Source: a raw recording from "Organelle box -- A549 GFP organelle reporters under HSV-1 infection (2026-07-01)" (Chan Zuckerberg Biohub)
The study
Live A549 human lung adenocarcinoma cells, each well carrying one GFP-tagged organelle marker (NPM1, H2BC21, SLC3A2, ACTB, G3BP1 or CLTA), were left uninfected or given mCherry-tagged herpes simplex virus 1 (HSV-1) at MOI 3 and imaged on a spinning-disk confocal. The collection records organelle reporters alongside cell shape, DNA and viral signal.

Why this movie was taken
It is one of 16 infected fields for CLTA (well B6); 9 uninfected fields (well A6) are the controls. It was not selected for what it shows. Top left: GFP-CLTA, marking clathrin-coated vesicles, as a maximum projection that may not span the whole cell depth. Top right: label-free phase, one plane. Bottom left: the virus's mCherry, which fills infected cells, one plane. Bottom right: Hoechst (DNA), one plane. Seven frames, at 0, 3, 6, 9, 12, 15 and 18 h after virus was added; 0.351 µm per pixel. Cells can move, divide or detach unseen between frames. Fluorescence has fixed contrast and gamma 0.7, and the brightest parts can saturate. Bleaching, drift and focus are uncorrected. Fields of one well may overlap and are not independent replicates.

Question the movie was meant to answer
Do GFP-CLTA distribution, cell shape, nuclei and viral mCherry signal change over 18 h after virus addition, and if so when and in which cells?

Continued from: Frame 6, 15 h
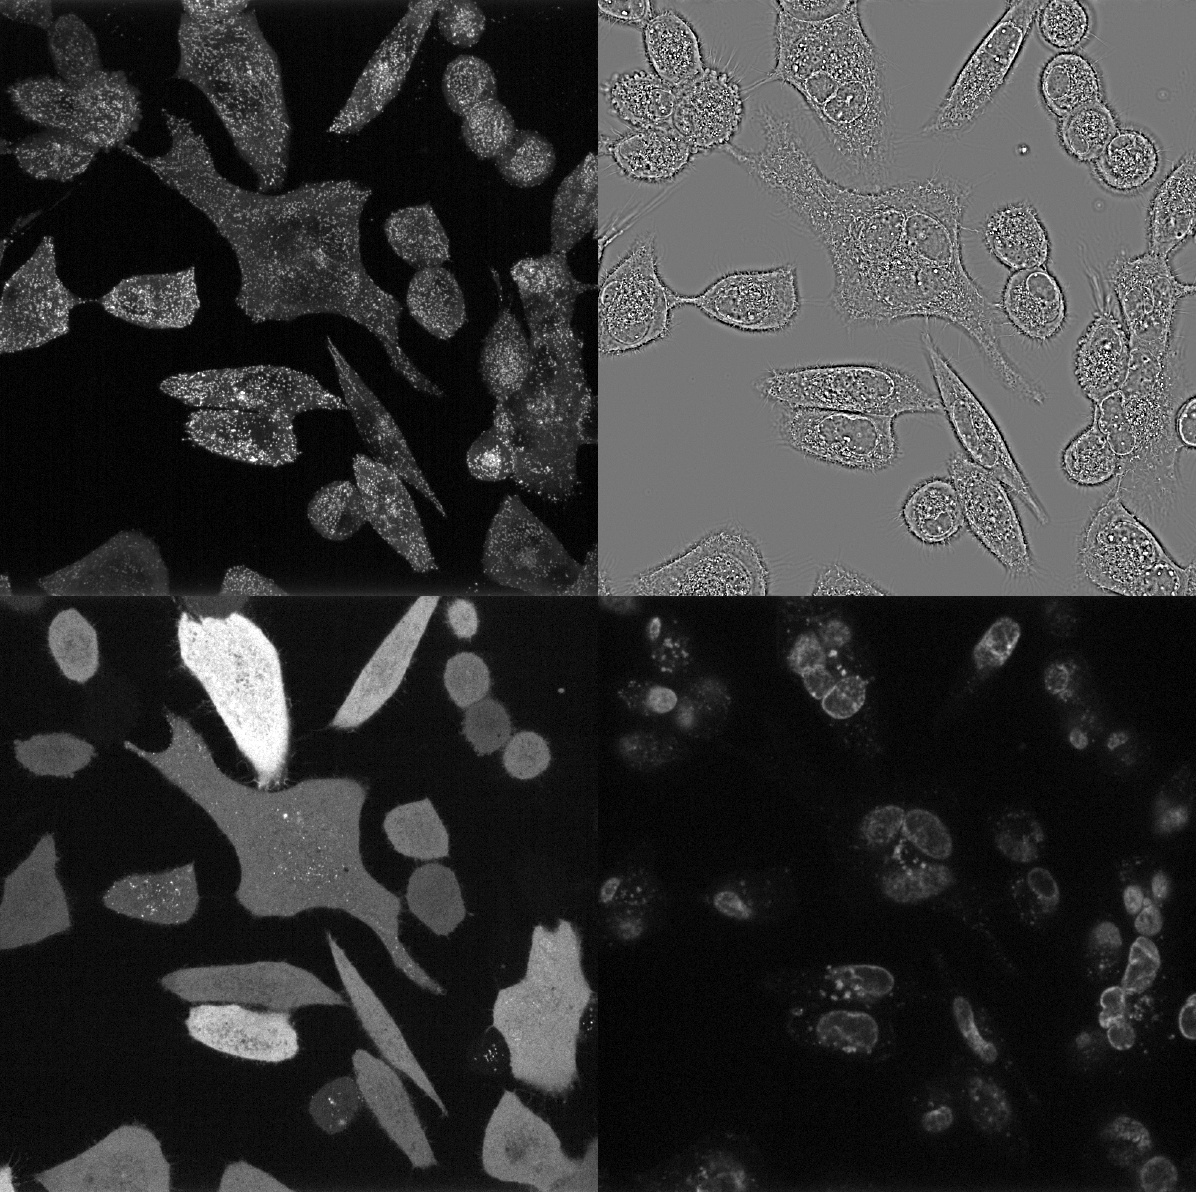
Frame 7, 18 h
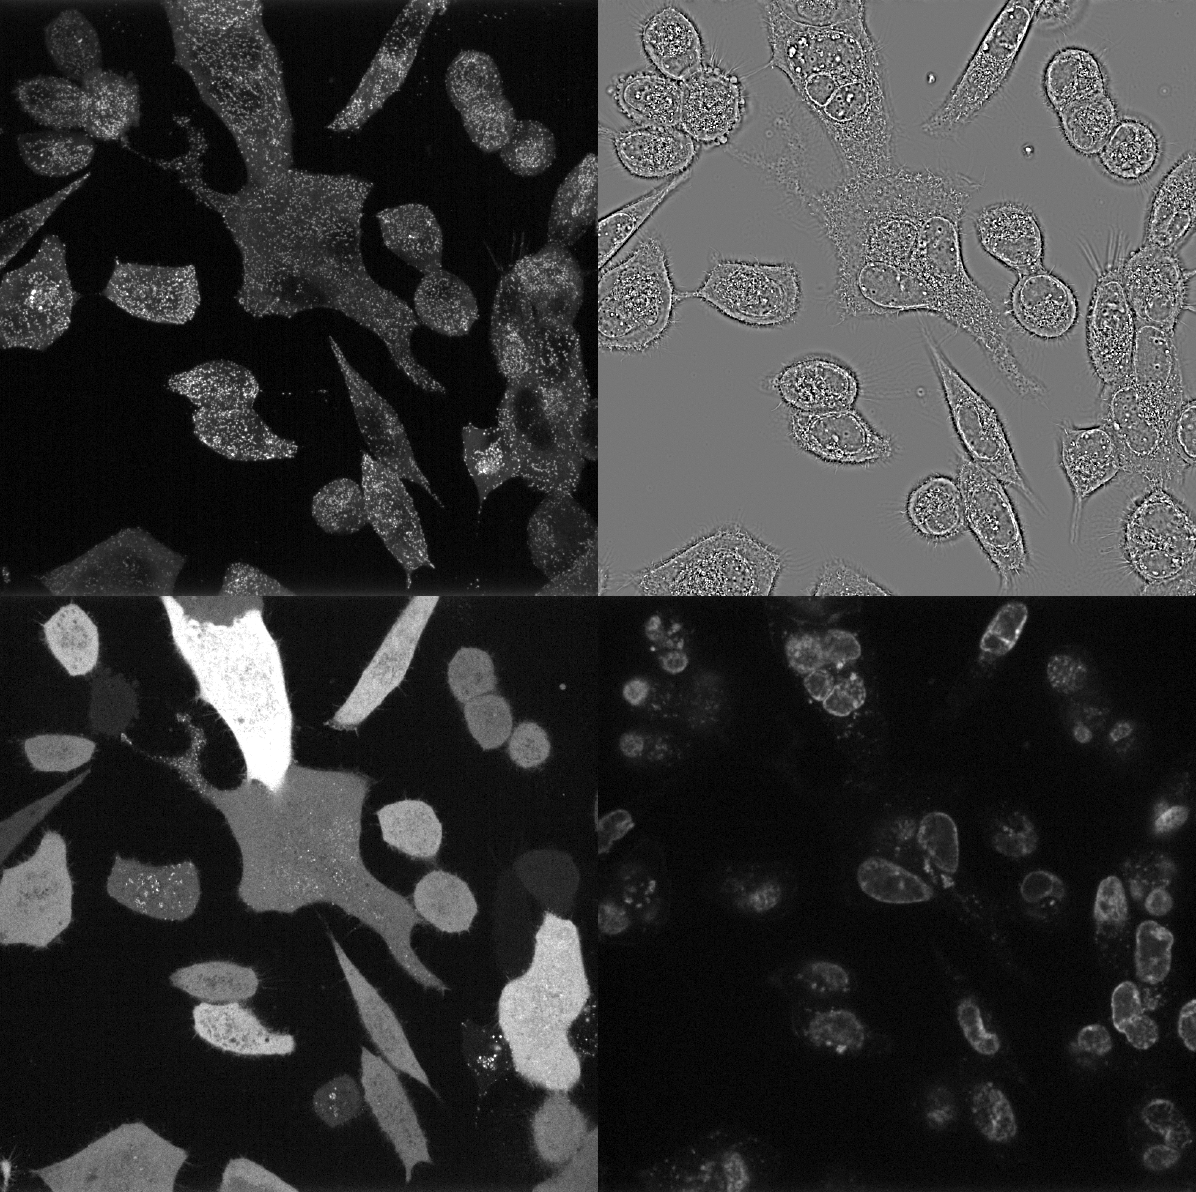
Viral expression keeps rising in many cells while the earliest level off, and most holdouts are starting: the compact upper-left cell and cells above and alongside the multinucleate mass now show faint mCherry. Its blebbing upper-left neighbour still has almost none. Both mid-field rounded cells have brightened clearly. The small cell beside the mass now has weak diffuse mCherry, similar to these late starters, beneath its bright specks, and it keeps its clathrin patch while putting out thin processes. The diffuse signal suggests low or early expression; the specks may be ingested material or lysosomal reporter.

The bright upper cell now abuts the central cell with no visible gap. The upper cell remains more than three times brighter, and the signal falls over about 12 µm at the junction, much like its tapering tip at 15 h. A thin overlapping tip explains this; a narrow or newly opened bridge is possible, but the two cytoplasms have not evened out.

Remodelling continues both ways. The elongated cell above the first mCherry-positive cell has shortened, leaving retraction fibres, while the central cell's upper-left process has thinned to a beaded remnant. Its clathrin stays scattered. Two of its nuclei now have large, smooth interiors and sharp Hoechst rims, consistent with replication compartments pushing chromatin outward, though better focus contributes.

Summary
HSV-1 turned a spread epithelial island into mostly retracted, reporter-positive cells, on staggered schedules. At 0 h the cells ran ordinary clathrin traffic, with scattered coated structures and clusters beside many nuclei, probably at Golgi and endosomes. One cell retracted by 3 h and was the first clearly mCherry-positive at 6 h, when retraction was already widespread. Cell cover fell from 72% at 3 h to 43% at 9 h and then held, while viral expression became clear in a subset of cells by 9 h and in most by 12 h; the last cells were only starting at 18 h. Many cells rounded before showing mCherry, but the central cell expressed it while spread, and others respread, so viral expression and adhesion loss are only loosely linked. Cells probably fused around the central cell between 6 and 9 h and at the lower right between 9 and 12 h. Compact juxtanuclear clathrin clusters weakened from 3 h and mostly disappeared while puncta persisted. From 12 h several nuclei showed Hoechst rims around smooth interiors, probably chromatin displaced by viral replication compartments. Most cells were still attached and intact at 18 h, so infection had remodelled the cells more than it had destroyed them.

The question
Yes for all four readouts, with different confidence. The mCherry result is clear: absent at 0–3 h, faint in a few cells at 6 h, filling about a third of the cell area at 9 h and three quarters at 12 h. Shape change is also clear, and often precedes mCherry. Two uninfected fields checked at the same times instead spread to 93–98% cover, kept dividing and showed no mCherry, while two other infected fields retracted like this one, so retraction is very probably caused by infection. Clathrin change is well supported: by one threshold, clusters fell from 19 at 0 h to 2–3 from 9 h, and also fell in both other infected fields, but held or rose uninfected. Cell thickness contributes, yet the central cell lost its cluster while spread, and a few cells kept patches. Nuclear change is the weakest here, since many nuclei are out of plane and average rim brightness does not rise; it does rise in the other infected fields and not in the uninfected ones. One well per condition, with possibly overlapping fields, limits all of this.

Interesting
1. Retraction often precedes mCherry. Incoming virus or early viral proteins may weaken adhesion before the reporter accumulates, or neighbours may respond to infected-cell signals. The uninfected fields make general imaging stress unlikely. The order is clear in several cells, the cause isn't. Immediate-early protein staining at 3–6 h, with UV-inactivated virus and mock controls, would test it.

2. Fusion appears selective. Two faintly positive compact cells vanish as the central cell gains a third nucleus and mCherry, and two negative cells become one evenly filled mass. Yet the upper and central cells meet by 18 h with more than a threefold difference across the junction. Fusion is usually rare in HSV-1 infection and is increased by syncytial mutations [PMC5962101], and multinucleate cells predated infection, so I hold it as probable rather than shown. Mixing differently labelled cells, with and without gB-deficient virus, and faster imaging would decide.

3. The small cell beside the mass keeps its clathrin patch and carries bright mCherry specks over weak diffuse signal at 15–18 h. It is probably a late or low expresser, perhaps also ingesting neighbours' material; I hold this loosely. Lysosome and viral-protein staining would separate uptake from expression.

